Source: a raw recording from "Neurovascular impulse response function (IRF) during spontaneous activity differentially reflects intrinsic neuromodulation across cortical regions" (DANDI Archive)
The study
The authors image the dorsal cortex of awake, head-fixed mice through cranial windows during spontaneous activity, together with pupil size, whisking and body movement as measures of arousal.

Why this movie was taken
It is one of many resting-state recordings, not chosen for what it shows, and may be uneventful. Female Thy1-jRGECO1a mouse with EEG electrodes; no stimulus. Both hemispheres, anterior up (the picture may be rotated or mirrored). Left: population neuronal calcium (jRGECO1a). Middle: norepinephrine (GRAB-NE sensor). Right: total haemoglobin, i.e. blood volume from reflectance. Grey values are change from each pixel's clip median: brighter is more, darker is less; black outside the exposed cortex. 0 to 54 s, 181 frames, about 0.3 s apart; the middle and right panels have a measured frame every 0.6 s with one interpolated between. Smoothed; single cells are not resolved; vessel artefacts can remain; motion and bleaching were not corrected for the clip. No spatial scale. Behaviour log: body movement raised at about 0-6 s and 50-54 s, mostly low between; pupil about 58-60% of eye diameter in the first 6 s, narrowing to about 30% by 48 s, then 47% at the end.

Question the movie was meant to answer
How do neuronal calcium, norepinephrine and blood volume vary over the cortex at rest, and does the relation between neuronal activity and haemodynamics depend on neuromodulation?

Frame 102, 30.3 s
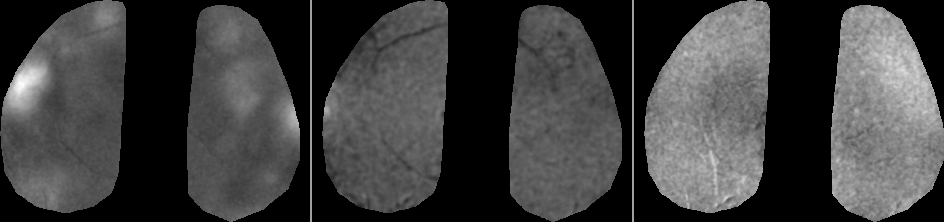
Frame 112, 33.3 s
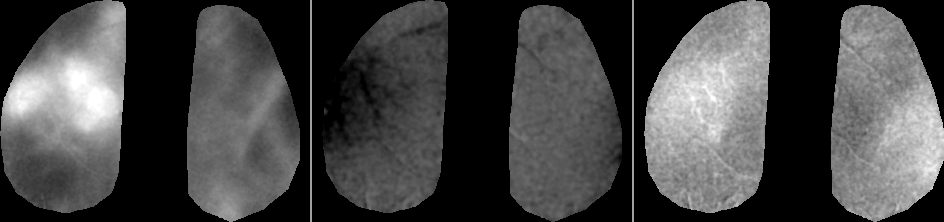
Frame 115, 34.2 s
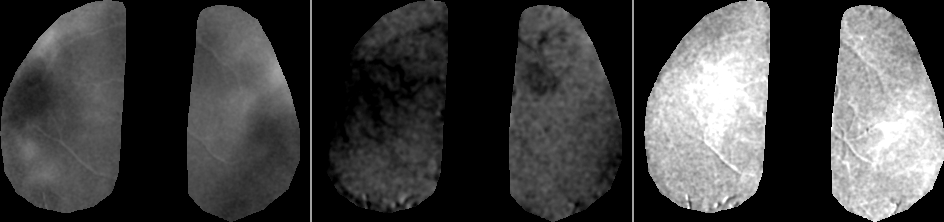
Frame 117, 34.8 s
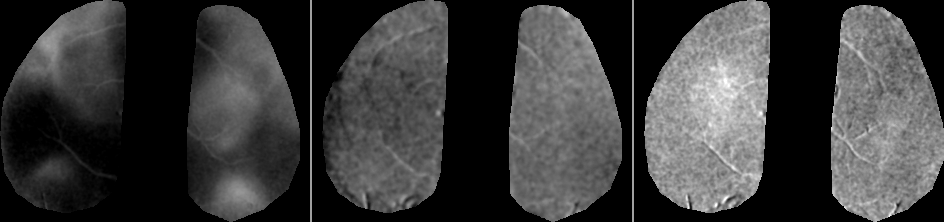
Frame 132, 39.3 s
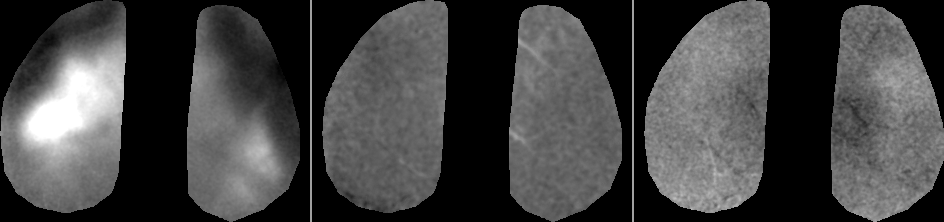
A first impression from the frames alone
A branching vessel tree darkens in GRAB-NE but does not match the vessels that fill with blood. Frames: from 33.3 to 34.2 s a tortuous dark tree extends from the lateral margin toward the midline in GRAB-NE, while total haemoglobin brightens along a different, more central set of branches and in tissue. By 34.8 s the tree is mostly gone. Opposite lateral cortex gains blood with much less darkening. Knowledge: haemoglobin absorption depends on oxygenation as well as total amount, and draining veins become more oxygenated during hyperaemia. Inference: the tree may be veins draining the active field, so the sensor channel may be giving an accidental picture of venous outflow; perivascular norepinephrine or sensor change is less likely but open.

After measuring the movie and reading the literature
Blood-filled vessels leave dark imprints in norepinephrine channel
For about two seconds a branching dark pattern crossed the norepinephrine picture of a mouse's cortex, and much of it lay on vessels that were filling with blood, so it is probably light absorbed by blood and left over by the correction, although a non-responding control sensor did not show it and a real norepinephrine fall is not fully excluded.

What could not be tested comes first. Arteries and veins can be told apart by oxy- and deoxyhaemoglobin, and a correction error by raw green images; neither is in the clip. The one available control, a mouse with a sensor blind to norepinephrine, came out against the simplest account: 0 of 16 of its high-blood frames show dark vessels, and 16 of 16 show brighter ones.

The biology at issue is a shadow. When cortex is active its surface arteries widen, and blood absorbs the light that excites and leaves a green sensor. Is the dark tree in the norepinephrine channel that shadow, draining veins, or a real fall of norepinephrine?

Seen: one event, four measured frames, about 33.0 to 34.8 s, with branches and a diffuse lateral darkening of at least 3%. Calcium activity begins laterally at about 31.8 s and reaches medial cortex at 33.3 s.

The first reader's claim that the tree misses the blood-filled vessels is mostly wrong. In frame 113, five of six tree pieces gain blood contrast and 74% of the tree lies within two pixels of a filling branch, against 20% by chance. The match is not complete: frame 115 fails, being heavily clipped; one piece gains no blood; lateral darkening exceeds the local blood gain.

Repeats: with frames chosen only by blood volume, dark-on-blood vessels appear in 10 of 16 frames of the same mouse's other clip and 14 of 16 in a clip of another mouse, but in 1 of 16 here, and in none of the other three movies. So two of five other movies repeat it, and this movie shows it essentially in one event. In the same mouse, the aligned tree darkens as it fills (r about -0.8), although displaced trees reach -0.76.

Venous reading: gain in total haemoglobin, lateral entry and branching suggest arteries (PMC5003860), but this is inference. In this movie a 0.6 s delay of the sensor fits as well as none.

Norepinephrine reading: the sensor leads blood volume by up to one sample at 33.0 s, on the lateral trunk and in the medial strip, and the mutant does not darken. A real fall in the diffuse part stays open; a vessel-shaped one is unlikely.

The favoured cause is therefore haemoglobin absorption imperfectly removed by the authors' correction, with a sign that differs between recordings for reasons untested. That vessels leave such residues is in print: PMC5003860 is nearest, PMC12119086 next. The source paper could not be found. What remains is a caution about local GRAB-NE decreases during hyperaemia, in two mice.

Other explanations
1) Venous outflow (first reader), about 10% as main cause. For: lateral trunks lack an early HbT gain; equal correlation with GRAB 0.6 s after HbT in this movie; straight, probably venous vessels leave imprints at other times, also in the mutant at frame 85. Against: 5 of 6 components gain HbT in frame 113, more typical of arterioles. Not tested with HbO/HbR.
2) Real local norepinephrine fall, about 12% as a contributor to the diffuse darkening, about 3% for the vessel tree. For: mutant mouse does not darken and its mean relation is positive (r +0.39, +0.22) against -0.73, -0.61 here; GRAB leads HbT laterally and medially at 33.0 s. Against: vessel-shaped, back within about 1-2 s, matched to blood-filled branches in frame 113. The lead is one 0.6 s sample and both panels clip.
3) Motion, about 2%: bipolar edges at bottom margin and straight vessel in frames 113-117, but the tree is unipolar.
4) Display, clipping, interpolation, about 1%: they exaggerate lateral darkness and the apparent mismatch, but branches are seen in unclipped pixels of measured frame 113.
5) jRGECO1a crosstalk (3-9%, PMC11177117): would be positive and diffuse.

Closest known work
Nearest opened: PMC5003860 (passages): wide-field GCaMP, strong vessel artefacts from haemoglobin absorption before correction, 'only minor vessel artefacts' after, limits of one average pathlength, artery/vein differences. Same: phenomenon and mechanism. Differs: GCaMP, evoked and averaged. 
PMC12119086 (opened in passages): GFP and GRAB sensors including GRAB-NE1m; vessel size inversely tracks GFP fluorescence; much of the GRAB response explained by GFP. Differs: mostly two-photon, uncorrected.
PMC11177117 (opened in passages): GRAB-ACh with this type of correction, corrected and uncorrected traces compared.
PMC7481125 (abstract only): retrograde dilation of pial arteries in awake mice.
Left as new: only an instance in GRAB-NE whose size and sign differ between recordings (clear dark trees in 2 of 6 movies), which is a caution and not a biological result.

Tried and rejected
First strict-threshold overlay gave zero overlap (99 px mask). It counts against my reading; frame-wise ridge maps gave the opposite, and I weigh these more because the mask was small and both channels share noise. Pixelwise ridge correlation in the tree region during the event is only -0.18 to +0.07 (frames 112-116), against mostly +0.35 to +0.65 in quiet frames; -0.18 is at the edge of its displaced range. Frames in a check were partly picked for enrichment, so a check repeated the test with frames picked by HbT alone; this movie then passes in 1/16 (3/16 with a low-HbT baseline). My earlier statement that the lag peaks at zero holds only for the same mouse's other clip. Vessel-pixel GRAB-HbT correlation in this movie is about zero (median 0.01 and 0.11). 
Could processing have produced it? The GRAB map is already corrected by the authors, and the correction can create or fail to remove vessel patterns: this is the favoured cause. Clip-median subtraction sets the zero but a nearby baseline shows the same tree. Smoothing and interpolation cannot draw branches, since measured frames show them. Clipping deepens the contrast between panels. Choice of a 54 s excerpt limits how often the event is seen.

